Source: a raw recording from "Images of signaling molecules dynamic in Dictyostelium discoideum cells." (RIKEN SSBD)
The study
The authors film starved Dictyostelium amoebae by confocal microscopy (Olympus FV1000, 60x/1.35 oil) to compare where and when two chemotaxis signals, soluble guanylyl cyclase (sGC, which makes cGMP) and the lipid PIP3, appear at the cell membrane. Other recordings use no stimulus, a micropipette gradient, a uniform step, latrunculin A or gc-null cells.

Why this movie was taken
It is the repeated-pulse condition. Wild-type AX2 cells, starved 5-7 h, sit in a flow chamber with 4 mM caffeine (blocks their own cAMP production) and 5 nM caged cAMP. A 1.5 s, 405 nm flash upstream, repeated every 21 s, releases cAMP that flows past within a few seconds. cAMP is not visible; flow direction is unknown. Three panels show one field: left, green, PHPKB-GFP (PIP3 reporter); middle, magenta, sGCN-Halo-TMR (N-terminal localisation region of sGC); right, merge. Single plane, 21 frames, 3 s apart, nominally 0-60 s, joining three 7-frame acquisitions (frames 1-7, 8-14, 15-21); pauses between them are unrecorded. One flash near each block's start is inferred. About 0.254 µm per pixel (inferred). Lightly smoothed, fixed contrast, no bleach or drift correction.

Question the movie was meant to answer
How, if at all, do the two reporters' distributions change in each cell over repeated brief cAMP pulses?

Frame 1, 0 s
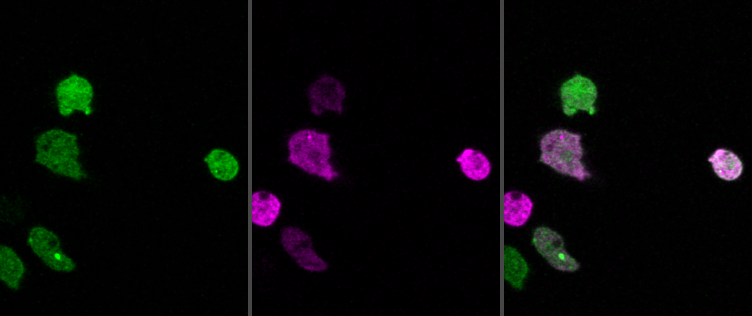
These are starved Dictyostelium amoebae, which chemotax toward cAMP. In established work, cAMP binding to the receptor cAR1 activates G proteins and Ras. PI3K then makes PIP3 on the inner membrane, PTEN helps remove it, and PIP3 promotes actin-driven protrusion. In parallel, soluble guanylyl cyclase makes cGMP, which acts through GbpC to promote myosin II assembly. PHPKB moves from cytosol to membrane where PIP3 forms, while sGCN reports where the cyclase's N-terminal region docks, not cGMP itself. With caffeine suppressing the cells' own cAMP relay, the brief pulses test whether both signals reach the membrane together and can be evoked again.

At this moment both reporters are mainly cytosolic, with no continuous membrane rim, so the cells look close to unstimulated. Some local activity is present: PHPKB is concentrated in two small protrusions of the uppermost cell, suggesting local PIP3, although the protrusions' thickness could contribute. The elongated lower cell holds a bright internal PHPKB spot, possibly a PIP3-bearing endocytic vesicle or a reporter aggregate. The large middle cell has slightly stronger sGCN in its tapered end. Expression varies widely, with two edge cells showing essentially one reporter each, so each cell must be compared with itself over time.

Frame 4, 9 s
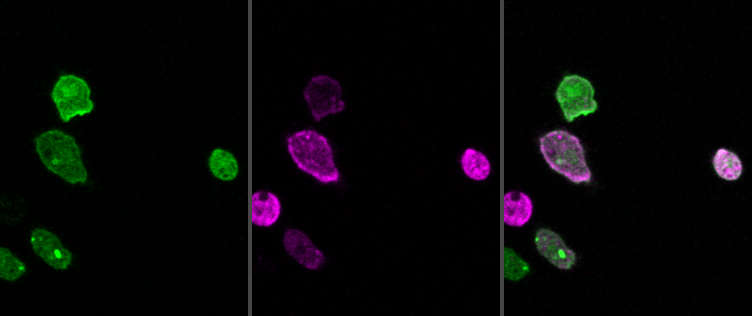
The first cAMP pulse has probably reached the cells: between 6 and 9 s both reporters move from cytosol to membrane. In the large middle cell, sGCN forms a nearly continuous rim, strongest at the tapered end, while its interior dims by about a fifth, so existing reporter is redistributing. The uppermost cell does the same: its sGCN edge looks faint only because it expresses little, and covers most of the perimeter. PHPKB rims appear in both cells and, relative to each cell's own cytosol, are equally strong; the uppermost cell's is densest along the protruding side. Both rims first appear within one 3 s interval, so their order of onset is unresolved.

Recruitment around most of the perimeter suggests cAR1 was activated on all sides, with PI3K outpacing PIP3 removal. An unstimulated cell from the same study shows only local patches, which supports a pulse response. In other work, sGC's N-terminal region associates with cortical F-actin (PMC11988041), so new cortical actin may provide its docking sites. The middle cell's jagged outline also smooths, perhaps as the cortex reorganises.

The response is uneven: the lower cell shows PHPKB spots but no clear rim, and the small right-hand cell stays mainly cytosolic.

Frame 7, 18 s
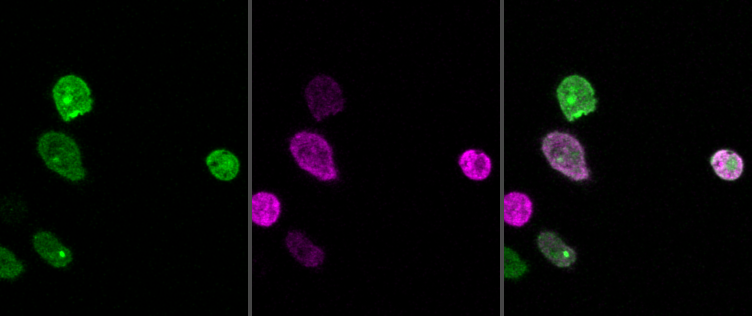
The two signals peak and shut down on different schedules. PHPKB is still rising at 12 s: its rim is stronger then than at 9 s in both the middle and uppermost cells, and their interiors are at their dimmest, so PIP3 synthesis still exceeds removal. sGCN is already past its sharpest rim. In the middle cell it becomes patchier at 12 s, yet its cytosol stays depleted through 15 s. Both reporters then leave most of the membrane between 15 and 18 s, and the interiors refill. sGCN keeps a slight tapered-end bias, and PHPKB stays along the uppermost cell's ragged protruding edge. PIP3 loss there is uneven, probably because local PI3K activity and actin feedback outlast the global signal, or because PTEN is scarce at that edge.

A later PIP3 peak could mean slower PI3K activation or slower removal; differences in reporter affinity remain possible. cAMP washing past, adaptation, or the self-terminating nature of an excitable response could all end it, and a brief pulse cannot separate them. sGCN release would also fit disassembly of cortical actin.

A PHPKB spot inside the uppermost cell, prominent from 15 s, may be an endocytic vesicle. The lower cell loses its edge spot by 12 s but keeps its internal one, which therefore does not follow the pulse.

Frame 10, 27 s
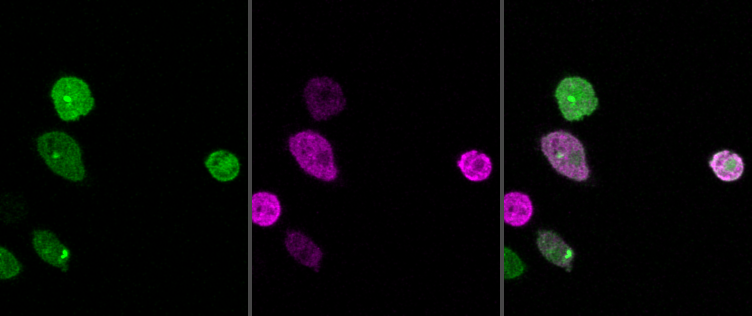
The cells are back near baseline between pulses. Neither reporter forms a new continuous rim through 27 s, although a second flash is inferred near 21 s. In the first block the rims appeared only between 6 and 9 s, so the same delay would put the next response just after this frame; silence here is not yet evidence of desensitisation.

The uppermost cell still holds PHPKB along its ragged edge at 21 s but has lost it by 24 s, and that edge rounds up. Its PIP3 patch therefore outlasted the global response, then collapsed, probably as local PI3K and actin activity ended. The middle cell's internal PHPKB spot resolves as a small ring at 21 s, supporting a PIP3-bearing endocytic vesicle; its sGCN stays cytosolic apart from the slight tapered-end bias.

In the lower cell, the long-lived internal PHPKB spot now lies within about 1 µm of the edge, beside a small protrusion, and elongates by 27 s without an sGCN counterpart. Vesicle movement or deformation explains this more simply than new PIP3 at the membrane.

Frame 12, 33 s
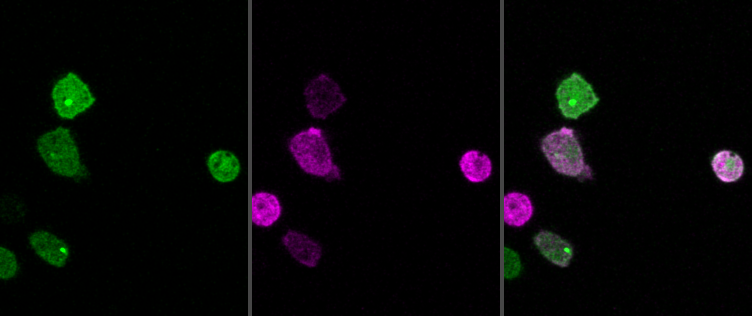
The second pulse has probably arrived, and it moves sGCN much more than PHPKB. In the middle cell, sGCN is still cytosolic at 30 s. By 33 s it concentrates in a new bump at the blunt end, about twice as bright as the cytosol, with a fainter extension at the tapered end, and forms no full rim. PHPKB is barely enriched in the bump, so thickness alone cannot explain the sGCN signal. New cortical actin there may be docking the cyclase at a site of protrusion.

The uppermost cell turns angular as sGCN shifts to its corners and about half its perimeter and leaves the interior. PHPKB gains at most a thin, patchy edge, far weaker than in the first response, so PIP3 production is slight.

The timing roughly matches the first response. In other work the sGC system recovers in 10-20 s but the PI3K system needs about 60 s (PMC10933043); pulses nominally 21 s apart would then re-excite sGC while PIP3 stays refractory. A smaller cAMP dose could also weaken both, and the bump could be spontaneous, since an unstimulated cell makes similar ones. The lower cell retracts its small protrusion; its PHPKB spot becomes compact, and only a faint, patchy sGCN edge appears. The small right-hand cell forms no rim.

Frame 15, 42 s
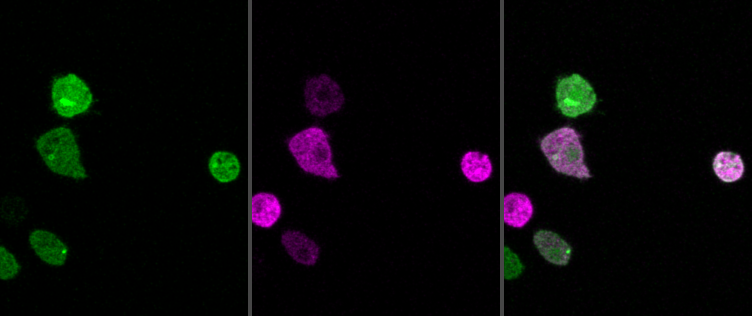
The weak second response is ending, and the cells return to a mostly cytosolic state as the third block opens. In the middle cell, sGCN still marks the blunt-end bump at 36 and 39 s, fading slowly, while the tapered end loses it sooner; little remains at 42 s, after the unrecorded pause. Release of the cyclase domain as the bump flattens fits loss of cortical actin docking sites, though actin is not labelled. No full rim formed in this cell in this block, so its second response stayed local.

The uppermost cell's partial sGCN edge holds at 36 s and is gone by 39 s, and its interior refills. Its slight PHPKB edge fades over the same time, and its corner is withdrawn by 42 s. Its internal PHPKB spot lengthens into a bar, perhaps through vesicle fusion or a focus change; the pause hides part of the transition. The middle cell's PHPKB ring persists beside a separate clear vacuole, supporting an endocytic vesicle, while a round sGCN-poor area that retains PHPKB is probably the nucleus. The lower cell's PHPKB spot shrinks steadily.

The third flash is inferred near now, so no response is expected yet.

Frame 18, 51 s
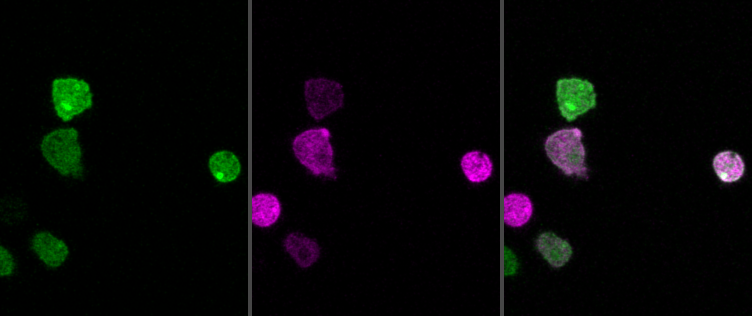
The third pulse has probably arrived: both reporters stay mainly cytosolic through 48 s, then sGCN shifts toward the membrane by 51 s, the same delay after block start as in the first response. In the middle cell, sGCN concentrates in a small new bump at the blunt end, twice as bright as the cytosol, with a faint rim along the flank. PHPKB is only slightly enriched in the bump. That end has now done this twice, so it may be primed for cortical actin assembly and cyclase docking, though unstimulated cells also make sGCN-rich bumps with little PHPKB. The uppermost cell turns angular again and gains an sGCN edge over about half its perimeter, with only a trace of PHPKB. The sGC pathway is therefore re-excitable; PIP3 has not yet clearly followed.

Internal PHPKB behaves separately. The middle cell's ring fades by 48 s; the clear hole seen then is probably the vacuole that already lay beside the ring, not the ring's remnant. The lower cell's long-lived PHPKB spot disappears between 42 and 48 s, with no membrane response at that time. The uppermost cell's bar resolves into round spots at 48 s and looks elongated again at 51 s, favouring clustered vesicles over one fused body. The small right-hand cell gains a bright PHPKB spot near its edge but no rim.

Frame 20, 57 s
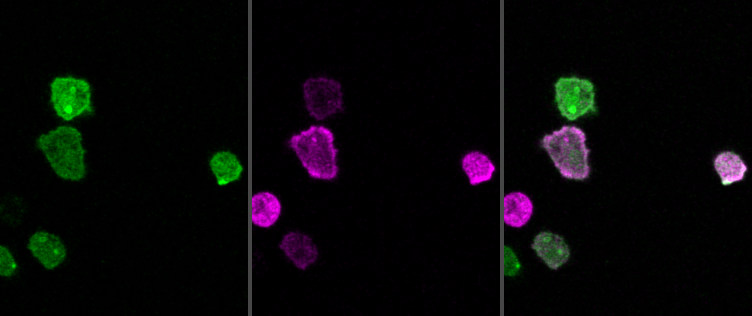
The third response becomes near-global for sGCN but stays modest for PIP3. In the middle cell, by 54 s the blunt-end bump broadens into a nearly continuous sGCN rim, still brightest at that end, as the interior dims by about a fifth; this persists at 57 s around a ruffled outline. The uppermost cell likewise forms an sGCN rim around most of its perimeter, clearest at 54 s. In both cells sGCN recruitment matches the first response, so docking is not progressively desensitised.

PHPKB does rim both cells, clearest at 54 s in the uppermost and by 57 s in the middle cell, but its gain is less than half that of the first response. PIP3 and sGCN recruitment have therefore separated. A longer refractory period for the PI3K system than for sGC, known from other work (PMC10933043), would explain this, with unrecorded pauses leaving the true intervals uncertain.

The small right-hand cell now responds locally: a point pushes out at its PHPKB spot by 54 s, with sGCN already concentrated along the adjoining edge, and by 57 s a second corner marks that edge's far end. PIP3 may have promoted actin assembly there, creating docking sites. The lower cell shows PHPKB spots, one ring-like and beside a clear vacuole, suggesting endocytic vesicles, and a faint, patchy sGCN edge.

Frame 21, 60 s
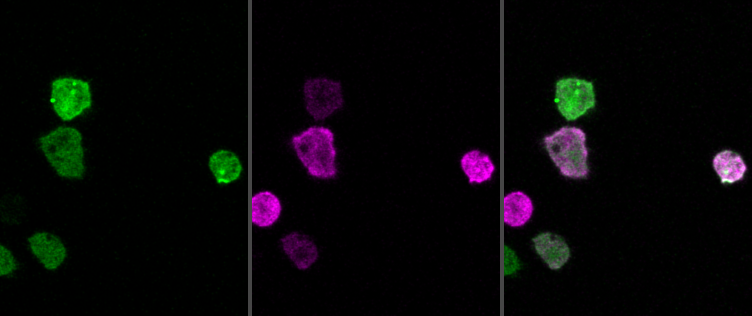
The third response is winding down. The middle cell's sGCN rim weakens and breaks up as its interior brightens, though the blunt end is still about twice as bright as the cytosol and part of the flank stays marked. The full rim appeared at 54 s, so this loss about 6 s later is no slower than the first rim's, which was still clear 6 s after it appeared. The uppermost cell's sGCN edge returns almost to baseline and its modest PHPKB edge has also faded, suggesting PIP3 removal has caught up.

In the small right-hand cell, sGCN fades along the edge between the corners while PHPKB stays concentrated at the lower one, with a second spot just inside, so PIP3 can outlast cyclase docking locally, perhaps where membrane is being internalised.

The lower cell loses its PHPKB spots and ring. The clear hole that remains already lay beside the ring, so it is a separate vacuole and not the vesicle after shedding PIP3; the middle cell's clear hole could likewise be an endocytic or contractile vacuole.

Over three pulses, sGCN recruitment recovers fully in the two responsive cells after a weaker second round, whereas PHPKB is strong only the first time.

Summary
Starved Dictyostelium cells sense cAMP through cAR1. In established work, this drives PI3K to make PIP3 and, separately, brings guanylyl cyclase to the cortex, where its N-terminal region binds F-actin (PMC11988041, PMC10933043). At 0 s both reporters were mainly cytosolic. Between 6 and 9 s, both formed rims in the middle and uppermost cells. sGCN was already near its maximum at 9 s, while PHPKB kept rising to a peak at 12 s. Both mostly returned to the cytosol by 18 s, though a PIP3 patch on the uppermost cell's ragged edge lasted until 21 s. The second response (33-39 s) was weaker and mainly sGCN: a blunt-end bump in the middle cell and a half-perimeter edge in the uppermost, with little PHPKB. The third began by 51 s and gave near-global sGCN rims in both cells at 54-57 s, as strong as the first, but PHPKB rims less than half as strong; by 60 s it was reversing. Reporter return could reflect cAMP washout, adaptation or excitable self-termination. The lower cell formed no clear rim, only faint sGCN edges in the second and third blocks, and the small right-hand cell responded only locally, late in the third block.

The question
Both reporters can move to the membrane and return: compare 0, 9, 12 and 18 s, then 33 and 42 s, then 48, 54, 57 and 60 s. They do not repeat alike. In both responsive cells, sGCN was strong, then partial, then strong again. PHPKB was strong, then barely detectable, then modest. Measured against each cell's own cytosol, the two cells agree, so apparent differences between them came mostly from expression. A longer refractory period for PI3K (about 60 s) than for sGC (10-20 s), reported in other work (PMC10933043), fits this, but the movie does not prove it. Pulse arrival is inferred, pauses are unrecorded, few cells are in view and there is no flash-only control, so dose and recovery cannot be fully separated. An unstimulated cell from the same study made local sGCN patches but no comparable rim in both reporters, so the rims are probably evoked. The order of onset is unresolved at 3 s, although the first PHPKB peak came later.

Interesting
1. sGCN recruitment recovered fully by the third pulse while PHPKB stayed below half its first gain, in both cells that carried both reporters. The sGC pathway may follow pulses that PI3K cannot. Confidence is moderate for the mismatch, low for the cause. Test with paired pulses at varied logged intervals, swapped fluorophores and PI3K inhibition.

2. The middle cell concentrated sGCN in blunt-end bumps at 33 and 51 s with little PHPKB. That cortex may be primed for actin assembly and cyclase docking independently of local PIP3, but unstimulated cells make similar bumps, so they may be spontaneous. Confidence is moderate for the mismatch, low for the link to cAMP. Test with an F-actin reporter and mock pulses.

3. In the small right-hand cell, a PHPKB spot at 51 s preceded a protrusion and edge sGCN at 54 s; the sGCN faded while PHPKB persisted at 60 s. PIP3 may seed actin growth, with docking sites turning over sooner. Confidence is low, from one event. Test with faster imaging and locally light-activated PI3K.

